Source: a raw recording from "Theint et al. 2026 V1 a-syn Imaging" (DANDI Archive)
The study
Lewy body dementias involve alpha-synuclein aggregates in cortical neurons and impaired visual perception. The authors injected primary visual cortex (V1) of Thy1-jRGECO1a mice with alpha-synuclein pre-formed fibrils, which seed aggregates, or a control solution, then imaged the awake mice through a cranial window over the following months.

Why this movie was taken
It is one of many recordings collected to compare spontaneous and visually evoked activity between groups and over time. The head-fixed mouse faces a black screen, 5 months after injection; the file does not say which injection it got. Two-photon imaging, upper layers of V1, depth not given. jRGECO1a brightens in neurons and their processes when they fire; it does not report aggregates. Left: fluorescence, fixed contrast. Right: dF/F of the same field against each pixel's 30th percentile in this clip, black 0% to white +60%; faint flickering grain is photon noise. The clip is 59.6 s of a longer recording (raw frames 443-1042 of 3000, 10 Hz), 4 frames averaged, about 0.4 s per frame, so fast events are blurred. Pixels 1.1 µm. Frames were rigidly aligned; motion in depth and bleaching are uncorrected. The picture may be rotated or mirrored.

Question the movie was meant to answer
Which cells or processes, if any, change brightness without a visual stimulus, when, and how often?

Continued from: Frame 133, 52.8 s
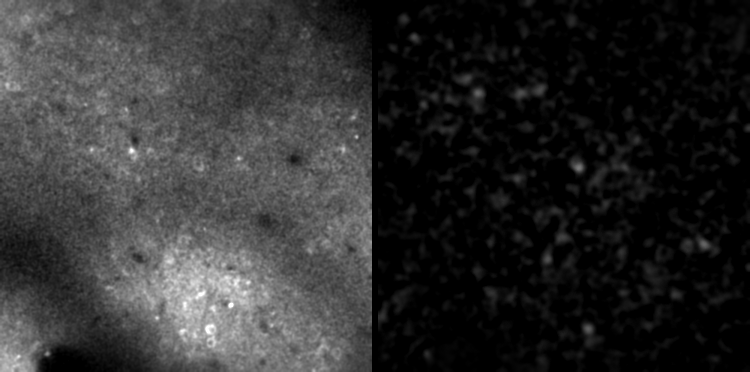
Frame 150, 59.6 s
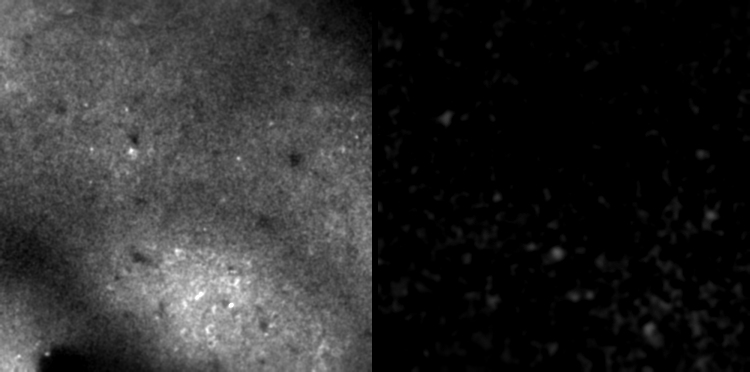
The clip ends as it began, with scattered neurons taking turns, but the neuropil now swings strongly. At 53.6-54.0 s it rises about 5% and about half a dozen somata fire, most strongly at 54.0 s one up and left of the steadily bright cell. Shared recurrent or state-related input is plausible.

From 54.4 s the sheet falls quiet, reaching the clip's deepest point at 55.2 s, about 16% below its typical level, with no active soma. The steady cell is dim, but neighbouring spots, dark holes and the overall fine structure remain sharp, so collective quietening is more likely than loss of focus. The right side leads recovery at 56.0 s with raised neuropil. A right-side neuron active at 53.6-54.0 s rises again, strongest at 56.4 s, so it probably fired twice.

The field dips about 7% at 57.6 s and rises 6% at 58.0 s. A neuron in the bright lower region then fires strongly at 58.4 s, along with an upper-left cell distinct from the one at 54.0 s. Both are quiet at 59.6 s, when the neuropil is again about 6% low and only a few weak spots remain, fitting calcium clearance during another lull.

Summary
In this awake V1, excitatory neurons report spiking as calcium-driven jRGECO1a brightening. Without a changing visual stimulus, recurrent and thalamic input and behavioural state probably drive them. Small, changing sets of somata fired for most of the minute: four stood out at 0.0 s, others at 10.0 s, and one central cell fired intensely at 36.4 s. Most signals faded within about 0.4-0.8 s, fitting short spike bursts and fast clearance; a few lasted longer, such as the central neuron's repeated bursts from 7.6 to 11.6 s and the steadily bright cell's right-hand neighbour from 17.6 to 18.4 s.

The neuropil fluctuated as one sheet. It rose about 5-14% above its typical level at 1.2, 4.4, 5.6, 8.4, 17.6, 25.6, 42.4, 45.2, 48.4 and 54.0 s, among other times, usually with several somata. More local groups fired at 26.8, 34.4 and 50.8 s, and about ten scattered cells at 30.0 s. It fell 10-16% at 2.4, 29.2-29.6, 30.8-31.2, 48.8, 50.0 and 54.8-55.2 s, with shallower lulls between. In these troughs somata, dark holes and compact bright spots kept their contrast, so collective quietening of axons and dendrites is more likely than movement in depth. The one clear movement was at 14.8-15.2 s, when the whole image smeared while its brightness hardly changed.

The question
The movie answers this largely. Scattered somata clearly brighten without a changing stimulus, a few at a time. Counting rises of at least 25% above the surroundings, and leaving out the blurred seconds, about 175 soma-sized spots gave about 300 episodes, and 65 spots were active more than once. The inverted signal gave none. Thresholds of 20% and 30% give about 320 and 110 spots, so the count is approximate. More cells are active when the neuropil is bright (correlation about 0.6), and almost none in the deep troughs. The diffuse neuropil also brightens and dims within 0.4-1.2 s, most strongly at 45.2 s (up) and 55.2 s (down). No individual dendrite or axon was confirmed as active.

True spike rates remain uncertain, because frame averaging blurs fast bursts and a small undetected depth movement could still contribute. With the injection unknown, the movie says nothing about the effect of alpha-synuclein. Three other recordings of the same dataset, one from this mouse and two from other mice, show similar sharp-focus fluctuations, so they are not peculiar to this clip.

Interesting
First, the sheet alternates between shared rises and shared lulls, most strikingly at 29.6-31.2 s (quiet, burst, quiet). Neuropil signals in mouse V1 are known to be coherent over at least 200 µm and to depend on brain state (PMC5519560), so a changing arousal state is a reasonable guess. A trough followed within 1.2 s of a rise somewhat more often than chance (8 of 17 rises against 29% of moments), too few to be sure. Recording pupil and running, with a calcium-insensitive second fluorophore, would separate state from movement.

Second, some neurons are far more active than others. The right-edge neuron fired in repeated episodes (for example 0.4-1.2, 7.6, 15.6, 17.6, 26.8-27.2, 39.6-40.0, 44.4-45.2 and 47.2-48.0 s), and its signal follows the field mean more than chance. The steady cell's right-hand neighbour also fired repeatedly (1.2-2.0, 17.6-18.8, 27.2, 30.0-30.4 and 48.0-48.4 s), but without such coupling. My confidence is good for repeated activity, low for coupling from one minute. The full 10 Hz recording would test this.

Third, the steadily bright cell is mostly baseline-bright, yet it is moderately raised at 1.2 and 45.2-45.6 s and dims in several lulls while its surroundings stay sharp. High expression, tonically raised calcium that follows the network, or partly unresponsive indicator in lysosomes, known for jRGECO1a (PMC4846379), could explain it; I cannot choose. Lifetime imaging with a suitable calcium sensor, repeated sessions and post-mortem staining for phosphorylated alpha-synuclein would help.

